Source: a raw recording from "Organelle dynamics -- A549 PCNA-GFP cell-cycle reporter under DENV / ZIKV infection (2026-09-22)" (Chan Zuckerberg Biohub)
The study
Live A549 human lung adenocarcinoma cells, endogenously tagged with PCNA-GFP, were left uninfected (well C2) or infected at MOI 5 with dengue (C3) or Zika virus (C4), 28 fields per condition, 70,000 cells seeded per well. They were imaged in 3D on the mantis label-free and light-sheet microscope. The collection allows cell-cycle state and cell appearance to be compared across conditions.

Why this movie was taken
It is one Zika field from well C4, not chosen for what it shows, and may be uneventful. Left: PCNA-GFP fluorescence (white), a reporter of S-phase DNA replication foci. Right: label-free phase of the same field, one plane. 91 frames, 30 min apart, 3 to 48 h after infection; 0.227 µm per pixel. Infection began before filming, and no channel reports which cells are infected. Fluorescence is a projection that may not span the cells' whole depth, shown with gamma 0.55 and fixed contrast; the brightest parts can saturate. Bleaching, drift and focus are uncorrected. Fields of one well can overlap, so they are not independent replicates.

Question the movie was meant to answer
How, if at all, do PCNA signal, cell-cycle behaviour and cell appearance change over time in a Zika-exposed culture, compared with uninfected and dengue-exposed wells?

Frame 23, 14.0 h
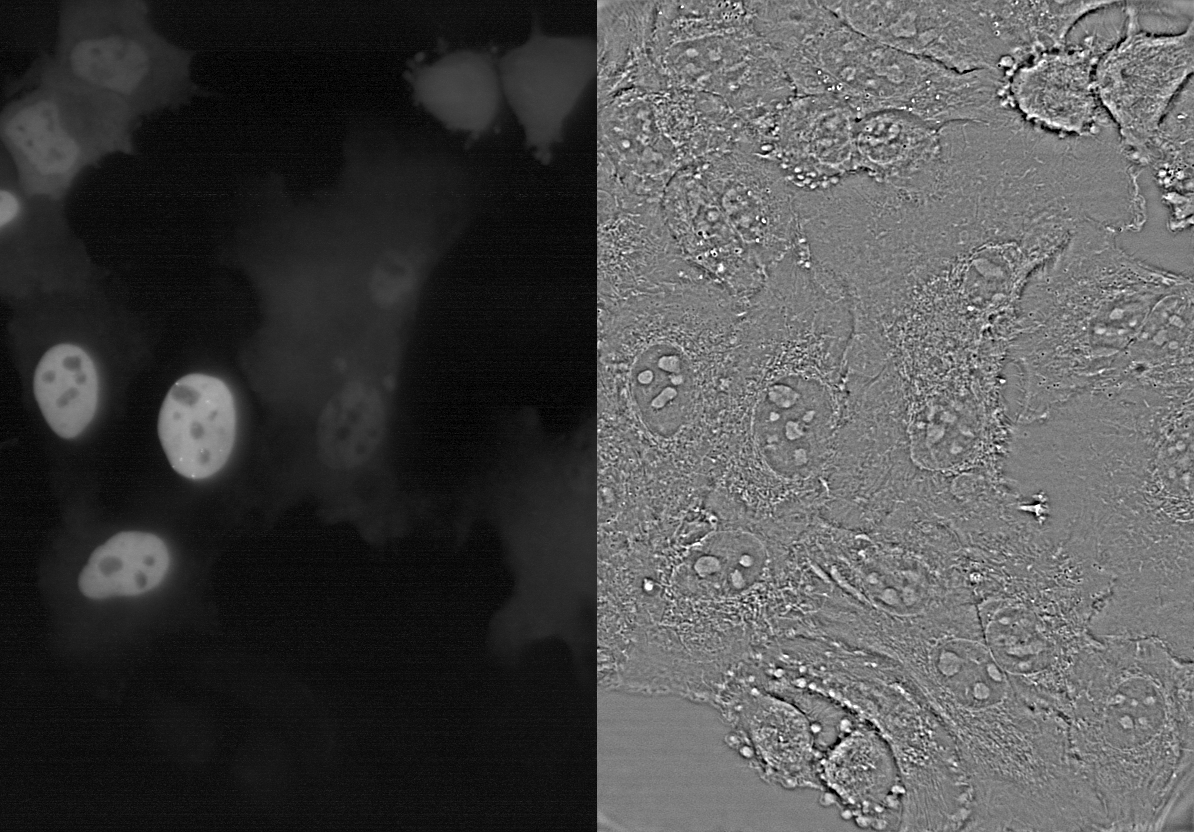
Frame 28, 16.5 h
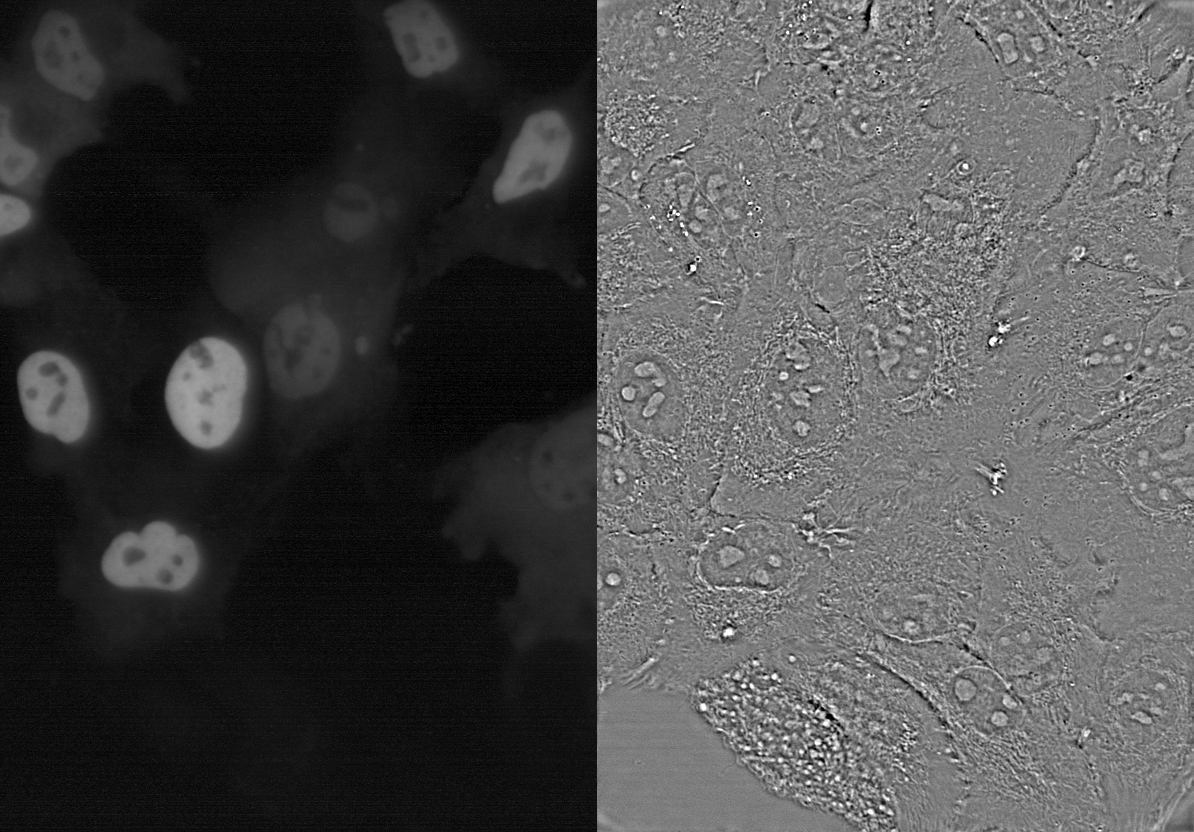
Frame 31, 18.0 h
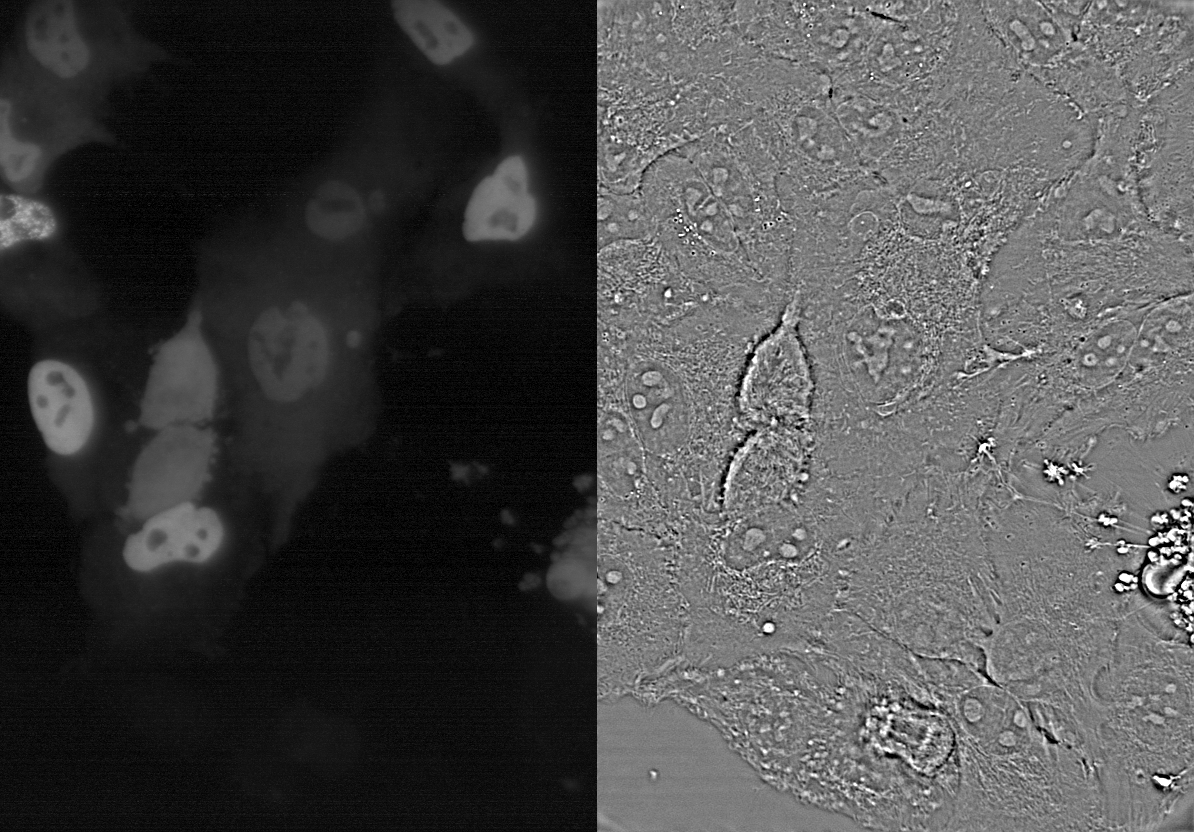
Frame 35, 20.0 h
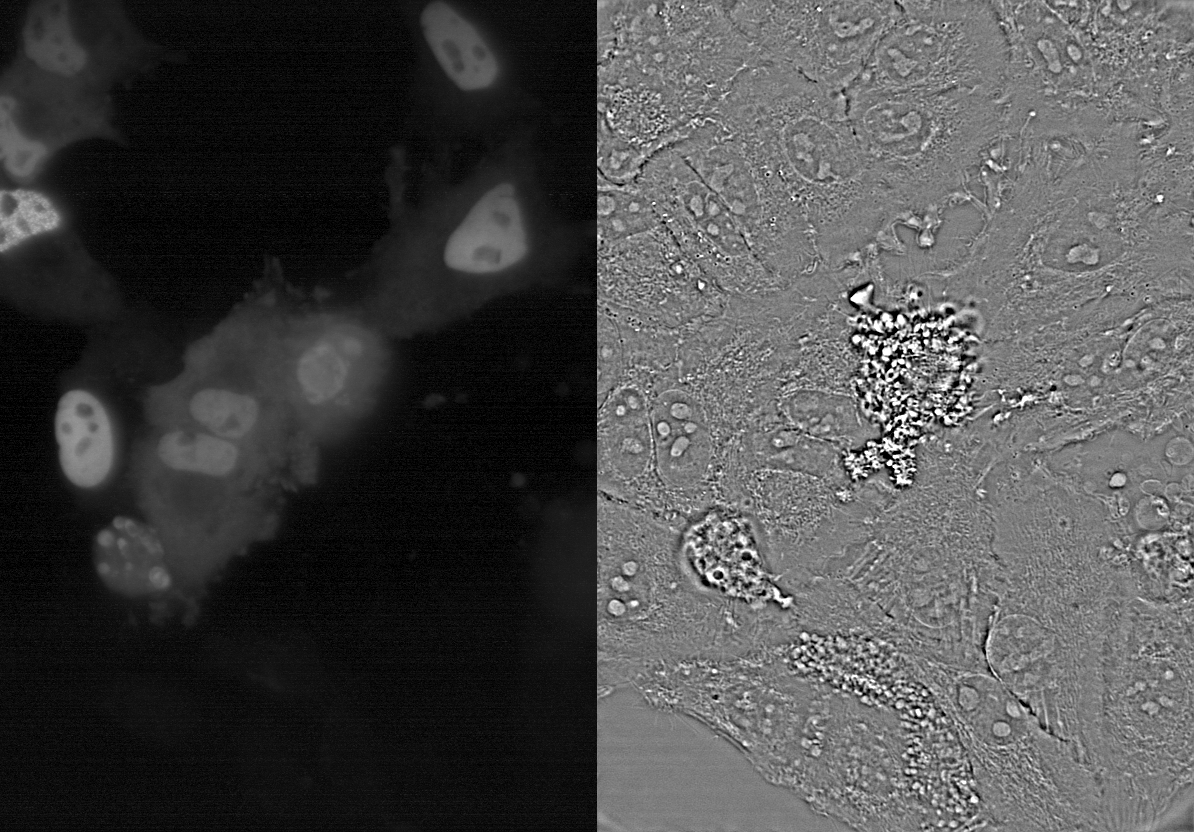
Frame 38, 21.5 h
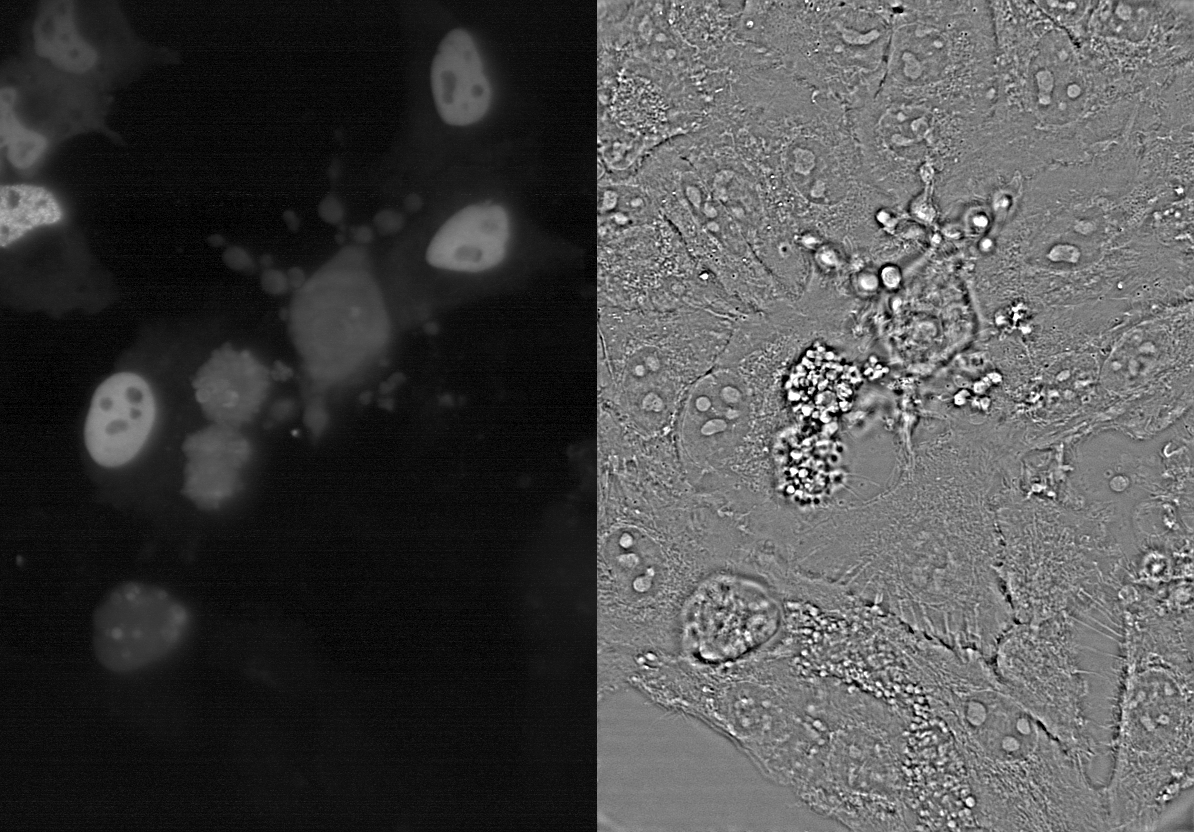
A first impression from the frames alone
Cells already replicating finish S phase and divide, but none of their PCNA-bright daughters visibly starts a new S phase. Seen: five nuclei with foci early (the giant cell's pair, kidney-shaped, elongated, small) all lose their foci and enter mitosis. Afterwards the kidney cell's daughters stay smooth for about 21 h until they die, and the elongated cell's daughters for about 33 h. The small cell's daughters die within about 3 h, too early to be informative. Only the edge nucleus appears to gain foci after the start. Because the daughters' birth was seen, smooth PCNA means G1 and not G2; an S phase lasting hours would not be missed at 30 min sampling. Inference: the deficit is specific to G1/S entry, while S, G2 and M run on. A549 cells have functional p53, so a p21-type arrest is possible. Weakly labelled cells dividing up to 47 h argue against a culture-wide block, so arrest may track infection, stress or reporter level per cell. The sample is only two informative sister pairs.

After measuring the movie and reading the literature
Four daughters did not restart DNA replication
In this Zika-exposed field, four cells born during filming showed no sign of copying their DNA for 20 to 34 hours, but two daughters in another Zika field did begin and one uninfected pair waited even longer, so the delay is real here and not shown to be caused by the virus.

The test that matters, Zika against uninfected daughters by sister pair, is inconclusive. The observation itself holds.

In the main field two PCNA-bright mothers replicate, lose their foci and divide at about 12.5 and 14 h. Four of four daughters re-form smooth nuclei without foci: one pair until death about 20 h later, the other for about 34 h to the end. Their median focus index is 0.042-0.050; control nuclei in S have medians of 0.071-0.121. A nucleus in the same field shows clear foci in the same frames, so projection depth and contrast are unlikely causes, though one dengue nucleus lost and regained visible foci. Births were seen, so smooth PCNA means G1 or G0.

In a second Zika field one pair born at about 8 h entered S within 4-6 h, while a pair born at about 17.5 h stayed smooth for 14.5 h and about 27 h. Thus 6 of 8 informative Zika daughters, 3 of 4 pairs, did not enter S. In three uninfected fields 17 of 18 daughters did, 15 within 20 h. Yet one uninfected pair waited about 39 h and over 43 h, longer than any Zika daughter, which meets the first reader's own refutation test. By pair, permutation gives one-sided p=0.052 and two-sided 0.14. I withdraw my earlier Fisher test: recounted, no entry by 14 h is 3/4 Zika against 2/9 control pairs, one-sided p=0.12. There is one well per condition, deaths end several Zika tracks, and infection is unmarked. Dengue was mixed: three of four entered S.

A defect confined to G1/S is not established. For it, five of five early S nuclei in the main field finished and entered mitosis, and one 0202 nucleus entered S, finished and divided. Against it, three Zika nuclei with long-lasting foci (at least 14 h, about 18-20 h, about 15 h) died without mitosis; one had lost its foci first. Control S phases lasted roughly 12-16 h. Death alone might explain these.

The nearest paper opened reports about 21% of PCNA-tagged A549 cells leaving mitosis with low CDK2 activity through p21, without virus. Glucose-deprived mothers also finish their cycle before daughters go quiescent. Zika-infected neural progenitors did not activate these checkpoints. What is left as new is a small set of mitosis-to-S intervals in Zika-exposed A549 cells. Cause and mechanism are untested; the archive's lineages for all 28 fields per well would be the next test.

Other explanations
(1) Spontaneous quiescence shared by sisters, 40%. For: uninfected pair A1/A2 (0046, born about frame 4-5) is smooth to about frame 83 and beyond frame 91, which meets the first reader's refutation test; quiescence in A549 is published. Against: only 1 of 9 control pairs waited that long. (2) Culture stress or density, 15%. For: many corpses; L1 and L2 also smooth. Against: a cell dim for PCNA appears to divide at about 47 h in phase (frame 89), which argues against a culture-wide block of division but does not show S entry. Density was not measured. (3) Missed foci, under 5%. For: the projection may not span the depth, and dengue nucleus D1 shows foci at frame 29, not 32, and again at 38. Against: an edge nucleus in the same field shows foci; control S phases last roughly 12-16 h. (4) Defect only at G1/S, with S, G2 and M normal: not established. For: five of five early S nuclei in the main field lost foci and entered mitosis; in 0202 a nucleus entering S at frame 5 lost foci by about frame 26 and divided at about 29. Against: 0202 T1 kept foci at least 14 h until it died; T2 kept them about 18-20 h, lost them and died without mitosis; the main edge nucleus kept them about 15 h and died. Death, rather than a replication fault, may explain these.

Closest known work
Nearest: PMC11876327 (passages opened): A549 with endogenous mRuby-PCNA; about 21% downregulate CDK2 after mitosis, dependent on p21. Same: cell line, kind of reporter, prolonged G1/G0 after mitosis. Differs: no virus. PMC10359942 (passages opened): after glucose withdrawal mothers complete their cycle and daughters may become quiescent, with p21 rising in G2/M; RPE1 cells, no virus. PMC9093132 (passages opened): Zika-infected neural progenitors do not activate G1/S or G2/M DNA-damage checkpoints; different cells, and it goes against assuming a checkpoint arrest. Abstracts only: PMC5133962 (Zika activates p53 in neural progenitors), PMC5364389 (p21 and mother S-phase damage), PMC5464964 (endogenous PCNA reads quiescence). Left as new: only the mitosis-to-S intervals in Zika-exposed A549 cells (8 daughters, 4 pairs), which my searches did not find in print.

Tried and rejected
Missed foci: judged unlikely from the in-field positive control. No S entry at all in the Zika well: rejected (T1, T2, two other 0202 nuclei at frames 5 and 8, main edge nucleus). Long smooth G1 unique to Zika: rejected (control A1/A2). Nuclear intensity as a quiescence mark: uninformative (E1 rises 0.09 to 0.29, control A2 falls 0.32 to 0.18, no bleaching correction). Limits of the count: several control births were read from sheets six frames apart (errors up to about 3 h); R1 was already in S at first tracking; sister assignment in the four-cell group q1-q4 and in some other pairs is assumed; control daughters u1/u2 were left out because tracking failed (u2 entered at about 11 h), P1/P2 because their birth preceded filming, and another 0046 pair was not tracked. Track N in 0202 jumps at about frame 30 from a dying nucleus to daughter B2. Earlier Fisher result withdrawn as miscounted. Literature searches for Zika or dengue arrest in A549 found nothing direct.

